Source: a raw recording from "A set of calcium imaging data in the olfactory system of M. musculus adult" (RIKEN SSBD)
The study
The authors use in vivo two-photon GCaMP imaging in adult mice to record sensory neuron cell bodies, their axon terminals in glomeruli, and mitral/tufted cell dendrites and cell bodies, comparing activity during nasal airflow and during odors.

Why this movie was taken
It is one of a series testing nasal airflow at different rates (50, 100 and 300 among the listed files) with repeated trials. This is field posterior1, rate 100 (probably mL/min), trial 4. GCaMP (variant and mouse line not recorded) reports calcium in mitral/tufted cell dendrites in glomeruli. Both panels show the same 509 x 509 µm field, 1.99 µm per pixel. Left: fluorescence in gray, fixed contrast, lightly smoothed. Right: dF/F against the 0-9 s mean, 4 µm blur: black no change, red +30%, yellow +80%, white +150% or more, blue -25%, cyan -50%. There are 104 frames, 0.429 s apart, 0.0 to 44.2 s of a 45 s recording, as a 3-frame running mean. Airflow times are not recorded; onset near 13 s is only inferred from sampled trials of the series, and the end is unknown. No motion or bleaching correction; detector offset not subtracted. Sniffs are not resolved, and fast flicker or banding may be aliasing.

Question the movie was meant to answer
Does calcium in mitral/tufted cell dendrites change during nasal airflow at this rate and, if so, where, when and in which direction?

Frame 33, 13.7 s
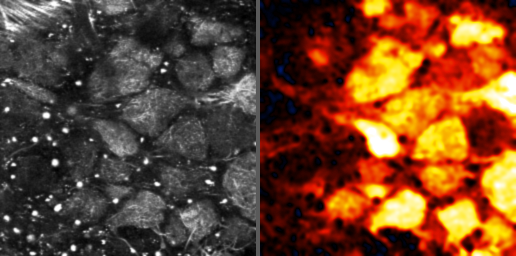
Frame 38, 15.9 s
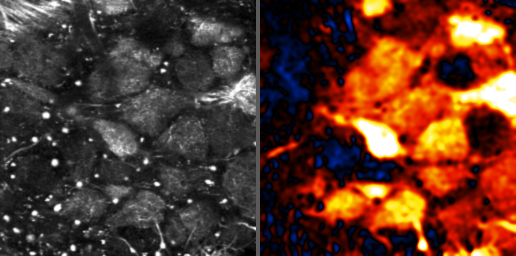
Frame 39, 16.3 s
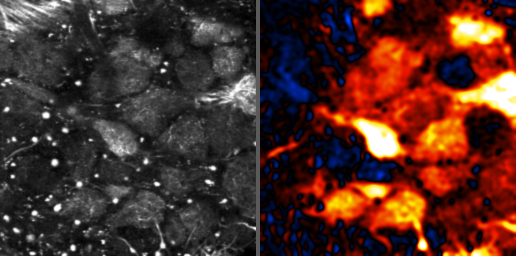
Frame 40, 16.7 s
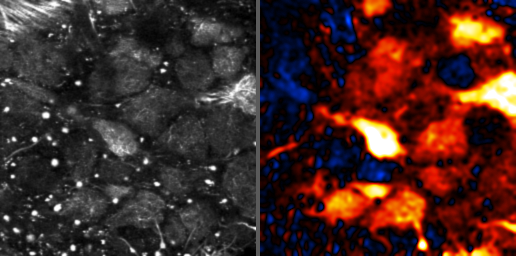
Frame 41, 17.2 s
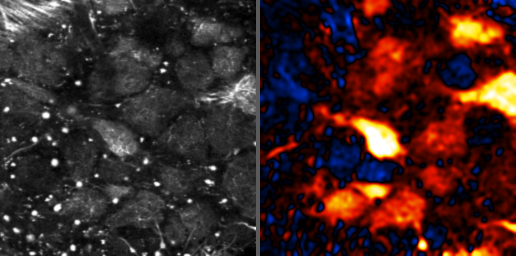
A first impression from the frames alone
One tuft goes up, then down, then up: core-first suppression and a weak rebound of about 15 s. Seen: this tuft rises one frame after its neighbours (13.7 s). By 15.0 s its core is dark while its rim is still raised. It is below baseline from 15.9 to 24.5 s and above it, with gaps, from 26.2 to 42.9 s. The later rise sometimes forms a ring around an unraised centre (39.1 s, 41.6 s). Known: glomeruli contain separate axon-rich and dendrite-rich compartments, and inhibition or loss of sensory input can both lower mitral/tufted calcium. Inference: suppression may start in one compartment or dendrite subset, followed by rebound or renewed breathing-linked input. The notes report the sign changes, but not the core-first order or the ring. Stray light from bright neighbours could fake the rim at 15.0 s, but not the late ring, when the neighbours are quiet.

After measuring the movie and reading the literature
One tuft rises, dips, rebounds; core-first unproven
In all six recordings of one patch of smell-processing tissue, one nerve-cell tuft brightens when air apparently starts, dims slightly and is mildly brighter after the air apparently stops, but the impression that dimming starts at its centre is best explained by stray light from bright neighbours.

First, what could not be tested: unaveraged frames, breathing, airflow timing, glutamate, GABA block, a no-airflow control and other animals. Cause is therefore open.

The reader saw one mitral/tufted tuft go up, down and up, and proposed that suppression starts in its core and ends in a ring-like rebound.

The sign changes hold in 6 of 6 movies, at rates 50, 100 and 300, against 3 of 96 region-trials in 16 other regions. Here the tuft peaks at +66% at 14.2 s, averages -5% over 16.3-24 s, and +11% from 26.6 s. The dip is the weak part: without correction it goes below the lowest baseline frame in only 3 of 6 trials, with half the surround removed in 6 of 6. The late rise exceeds every baseline frame in 5 of 6. It begins as persistent neighbours switch off near 24 s, probably airflow offset. Field-wide sharpness is steady, though a small focus change is not excluded.

Core-first suppression is not established. The raised rim at 15.0 s continues into dark tissue outside the tuft and is strongest facing bright neighbours (51-53 units, against 29-32 facing away and 26 in the core). A model with one tuft time course plus blurred neighbour signal, fitted on three trials, cuts the error at 15.0 s by about 40-50% in the three others, and two other low-response glomeruli show the same gradient in 6 of 6. Half-fall times give the core no lead beyond one frame in any trial, under either correction. Against my reading: uncorrected, the rim is later in 6 of 6; zero crossing still favours the core, beyond a frame in 1 of 6 (surround correction) or 3 of 6 (glow model); and the model under-predicts the neighbour-facing rim. I therefore keep about 8% for a real core lead.

The ring fails at its cited frames: the difference stays within the baseline range. A late average deficit in the core appears in 6 of 6 but is 1.3-4.5 points, inside a left-weighted, patchy pattern partly inflated by a repeated 0.3-0.5 pixel drift. It does not show separate compartments. Nor is the tuft later than most neighbours once scaled to its own peak.

Display processing (3-frame averaging, smoothing, dF/F colour) could produce the rim and ring, but not the sign changes, which are in the gray images.

The nearest opened paper, PMC8059884, reports biphasic and suppressed glutamate signals in mitral/tufted glomeruli with odors, with suppressed calcium tracking suppressed glutamate. What is left is one airflow-driven tuft, in one animal, with a modest lasting elevation of unknown cause. The probable source paper, Iwata 2017, could not be read.

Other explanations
(1) True core-first suppression, about 8%. For: uncorrected order in 6 of 6; zero crossing core-first in 6 of 6 at 0.5 x surround and by more than a frame in 3 of 6 under the glow model. Against: half-fall shows no lead beyond a frame in 0 of 6 under both corrections, and under the glow model the mid shell leads the core in 6 of 6; zero crossing is sensitive to small leftover glow. The centre-lowest gradient in two other glomeruli could also be read as a general core effect, but it continues outside them.

(2) Real spatial inhomogeneity of the late rise, about 20%. For: maps correlate between trials (r 0.63-0.83 at rates 50 and 100) and the core is weaker in 6 of 6. Against: r only 0.15-0.46 with 300_4, core rank 0.00-0.39 among random disks (one of six at 0.00), left-weighted rather than ring-shaped, shared drift, fixed reporter structure.

(3) Whole sequence is stray light or sideways motion, about 5%. Against: the dip is opposite in sign to the surround; the late surround is only about +1 to +3 units in rate-100 trials, up to about +8 next to the tuft in 300_4; 0.4 px shifts change zone means by at most 1.4 units.

(4) Focus or brain-state drift causes the late rise, about 15%. For: it lasts to the record's end; fine-structure contrast inside the tuft rises late by roughly 5-20% in all six, which brightening or a local focus change could give; bright structures fade by 0-4.5%. Against: field-wide fine contrast changes by about 1% or less, median brightness stays within about 8% (largest in 300_4), and most neighbours do not rise. A small axial shift is not excluded.

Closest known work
Nearest opened: PMC8059884 (opened, passages): mitral/tufted glutamate and calcium imaging in mouse glomeruli. Same: biphasic excited-and-suppressed glutamate responses (3.5% of glomerulus-odor pairs) and pure suppression (7.2%); suppressed calcium nearly always came with suppressed glutamate. Differs: odorants rather than plain airflow; I found no late elevation or core-rim comparison in the passages read. Left as new: one airflow example with a late elevation.

PMC13116878 (opened, passages): basal glomerular activity depends on nasal airflow; summarises airflow responses in about 50% of glomeruli for sensory axons and 80% for mitral dendrites (Iwata 2017). Differs: basal levels, no offset dynamics.

PMC6597857 (opened, passages): some mitral/tufted cells are suppressed by inhaling clean air. Differs: phasic, per inhalation, single cells.

PMC11908152 (opened, passages): excited and suppressed mitral/tufted glomeruli in one field, with odor. Differs: concentration dependence.

PMC6265328 (opened, passages): functional microdomains inside glomeruli are rare (about 5%) in control mice. Differs: sensory input and odor tuning, not timing.

PMC3610170 (opened, passages): optically sectioned responses respect glomerular borders; this counts somewhat against strong glow between glomeruli. Differs: odors, no within-glomerulus timing.

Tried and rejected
Surround coefficients 0 to 1: the answer for zero crossing depends on the choice (at 1.0 the core leads by up to 0.7 s, probably over-subtraction), so half-fall is preferred, a choice made after seeing the data. A plain stray-light model was tested on held-out trials and is good but imperfect. A clean ring was rejected after sector analysis and drift registration. Sideways drift as the cause of the late rise was rejected by shift-only controls. My earlier reading that glomerulus (80,157) shows the same dip and rebound was narrowed: its late rise passes 2 SD in only 2 of 6. Regions and thresholds were hand-set.

Processing: the 3-frame mean blurs timing to about 1.3 s and can turn a small lag into a one-frame difference; smoothing mixes rim with outside light; 8-bit display, dF/F colour on a dim tuft and the unsubtracted detector offset alter percentages. These could make the rim and ring impressions, but not the sign changes, which are also in the gray frames. A check's script failed midway and a check returned nothing; both were rerun.

